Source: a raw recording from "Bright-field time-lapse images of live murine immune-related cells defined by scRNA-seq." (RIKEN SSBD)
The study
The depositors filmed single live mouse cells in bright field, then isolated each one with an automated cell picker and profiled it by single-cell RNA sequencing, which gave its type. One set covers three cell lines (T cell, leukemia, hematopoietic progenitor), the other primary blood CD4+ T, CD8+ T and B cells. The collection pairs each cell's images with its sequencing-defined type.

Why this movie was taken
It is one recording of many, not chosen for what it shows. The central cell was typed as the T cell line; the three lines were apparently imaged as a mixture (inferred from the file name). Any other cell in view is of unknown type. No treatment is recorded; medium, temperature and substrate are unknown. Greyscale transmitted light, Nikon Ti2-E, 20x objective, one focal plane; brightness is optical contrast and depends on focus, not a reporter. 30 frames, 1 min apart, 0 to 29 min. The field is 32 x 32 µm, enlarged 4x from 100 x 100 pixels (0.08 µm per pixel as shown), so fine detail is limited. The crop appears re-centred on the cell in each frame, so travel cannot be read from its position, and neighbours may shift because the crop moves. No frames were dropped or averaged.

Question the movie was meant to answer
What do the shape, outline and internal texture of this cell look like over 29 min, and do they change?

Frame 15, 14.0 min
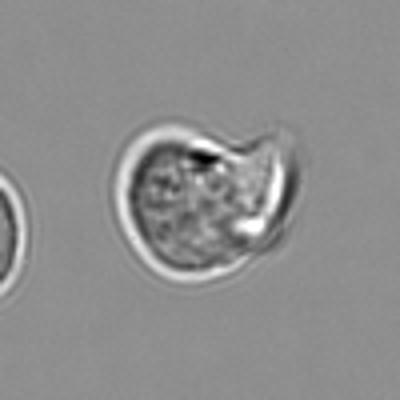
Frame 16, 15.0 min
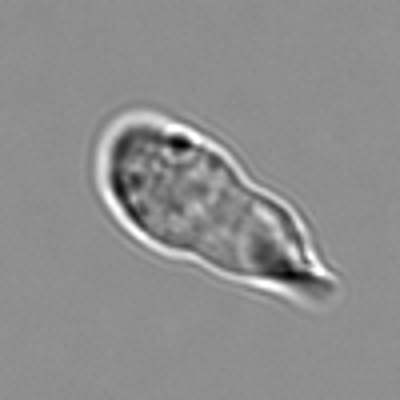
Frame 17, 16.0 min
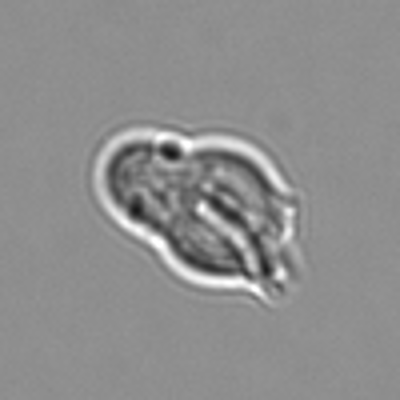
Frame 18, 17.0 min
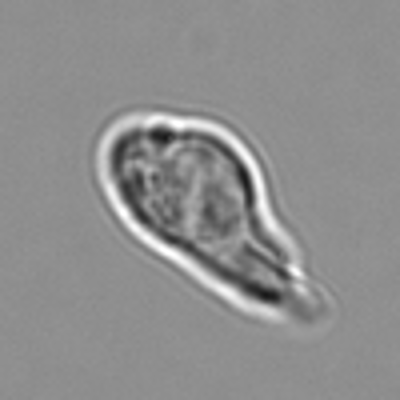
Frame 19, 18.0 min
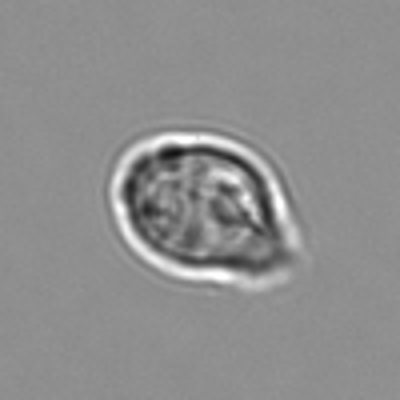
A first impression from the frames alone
The tapered end leads and the blunt end trails, with no visible uropod or trailing fibres. From 14-15 to 22 min the cell covers about 64 µm by the notes' background tracking. The narrow, creased or veiled pole faces forward, while the rear stays a smooth rounded cap with a strong rim and no knob, tail or trailing fibres. Migrating T cells are usually described with a spread front and a narrow uropod, so this outline is close to the reverse. The end-to-end coordination supports active locomotion: the front extends from a nearly still rear at 15 min, then the rear catches up at 16 and 18 min. Weak adhesion or a swimming-like, low-friction mode could explain the absence of a drawn-out rear (inference). No neighbour is in view during the run, so drift or flow is not controlled locally.

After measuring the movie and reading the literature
One fast T-line cell: pointed front only intermittently
In one seven-minute run, a single mouse T-line cell travelled about 64 µm with a rounded rear, and its front was clearly pointed in only three of eight frames, which looks like ordinary cell crawling without a visible tail rather than a steady reversed shape.

The claim tested is that a running T-line cell leads with its tapered end and trails a blunt end. The count limits it: one cell, one run, eight frames. The front is strongly tapered in three (15, 17, 21 min), mildly in two and not in three. At time zero the same cell had its narrow end at the rear. The tests that would settle mechanism, neighbours or beads during the run and polarity markers, cannot be done on this movie.

What is seen. The cell moved 64.2 µm in seven minutes, 63.5 net, at 5.7-12.8 µm/min, then nearly stopped. Movement is read from the faint background, with clear frame-to-frame peaks; the two-frame consistency check fails inside the run for lack of overlap, though a speck agrees there across one step. The rear is blunt in eight of eight frames, 7.2-9.8 µm wide at 2 µm from its tip. No trailing fibre is seen, but the measure barely registered the trailing spike of frame 1, so fine fibres could be missed. All three strong tapers point forward and survive removal of the halo; three of three is weak evidence.

The front gained 8.8 µm while the rear moved 0.9, then the rear made up 13.8 µm; a second catch-up followed between 17 and 18 min. Other intervals are less distinct. This favours active crawling over drift at about 70%. Drift keeps about 15%: no neighbour is in view, and a near-round progenitor in another movie travelled 148 µm without axis alignment.

What is untested. Contraction, adhesion and swimming are inferences. One still-rear interval hints at a hold on the substrate. Speed exceeds swimming Dictyostelium but does not exclude gliding, and the lymphocyte-swimming paper could not be read. Internal polarity is weakly supported: the dark granule lies rearward in five of eight frames, but texture is coarser in front in three. The pointed front may be a folded or edge-on sheet.

Could the data form produce it? One focal plane can hide a small uropod or make a sheet look pointed; this is not excluded. Re-centring hides travel but does not change shape; enlargement 4x limits fine detail; no averaging or dropped frames. One-minute sampling may miss shapes between frames.

None of five other movies repeats it, but none of the three other T-line cells ran, so prevalence is unknown. The record is silent. Nearest opened paper, PMC2276041, describes a broad front and narrow uropod; what is left as new is one run whose outline departs from that at times. It is a modest case of known amoeboid motility.

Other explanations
(1) Passive drift or flow, about 15%. For: no local control; a near-round progenitor in another movie moves 147.6 µm with axis unrelated to travel (could also be active; headings spread, resultant 0.83). Against: rear still while front extends (1 interval), axis aligned in 6 of 8, stop within a minute. 
(2) Swimming or low-friction gliding, not tested; about 15% as a form of the active motion. For: no drawn-out rear. Against: one interval with a nearly still rear hints at a hold; steps of 5.7-12.8 µm/min exceed about 3 µm/min of swimming Dictyostelium, but fall within or below gliding (17-18 µm/min), so speed does not exclude gliding, and a lymphocyte comparison could not be read. 
(3) Uropod at the narrow leading end, about 5%. For: no markers; texture coarser in front in 3 of 8 frames. Against: veils and ruffles form at that pole (f23-27), dark granule at the other. 
(4) Small uropod or fibre hidden by focus or projection, about 15%; overlaps with the main explanation. 
(5) Halo or segmentation artefact for the taper in f16, 18, 22: unlikely, survives erosion. 
(6) Atypical or mistyped cell: outline 171-212 µm² in the run v 218-273 µm² in sampled frames of the three other T-line cells; not testable here.

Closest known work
Nearest opened: PMC2276041 (passages): T cells in 3D collagen, hand-mirror shape, broad ruffling front, uropod about 3-5 µm long. Same: polarised amoeboid motion. Differs: rear projection there, none resolved here; 3D there, dish here. Left as new: one run with a blunt rear and intermittently pointed front. 
PMC3619129 (opened, passages): dominant-negative ezrin reduces uropod formation and impairs 2D migration; here a fast run without a visible uropod, unperturbed, unmarked. 
PMC13503823 (opened, passages): endo-lysosomes at the T-cell uropod; the granule here is unidentified. 
PMC3212573 (opened, passages): Dictyostelium walking, gliding (17-18 µm/min), swimming (about 3 µm/min); different organism. 
PMC4328143 (opened, passages): pear-shaped stable-bleb cells with a large spherical front; opposite taper, stable shape, confinement. 
PMC9614430 (opened, passages): review of motility without strong adhesion. 
PMC7499394: tried, not available, not read. PMC3770602, PMC3826749: search abstracts only.

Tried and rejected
Lag-2 closure failed for triples starting at f15-21 for lack of overlap; lag-3 was computed but not examined. First neighbour tracker returned nothing; its replacement shows the neighbour edge itself shifts and is absent during the run, so it is no flow control. Darkest-spot tracking jumps to the front spike in f16, 18, 22. Leukemia registration weak (minimum 0.28), speeds not used. High-gain view saturated. No permutation test across frames was run; with 3 tapered frames it would be weak.

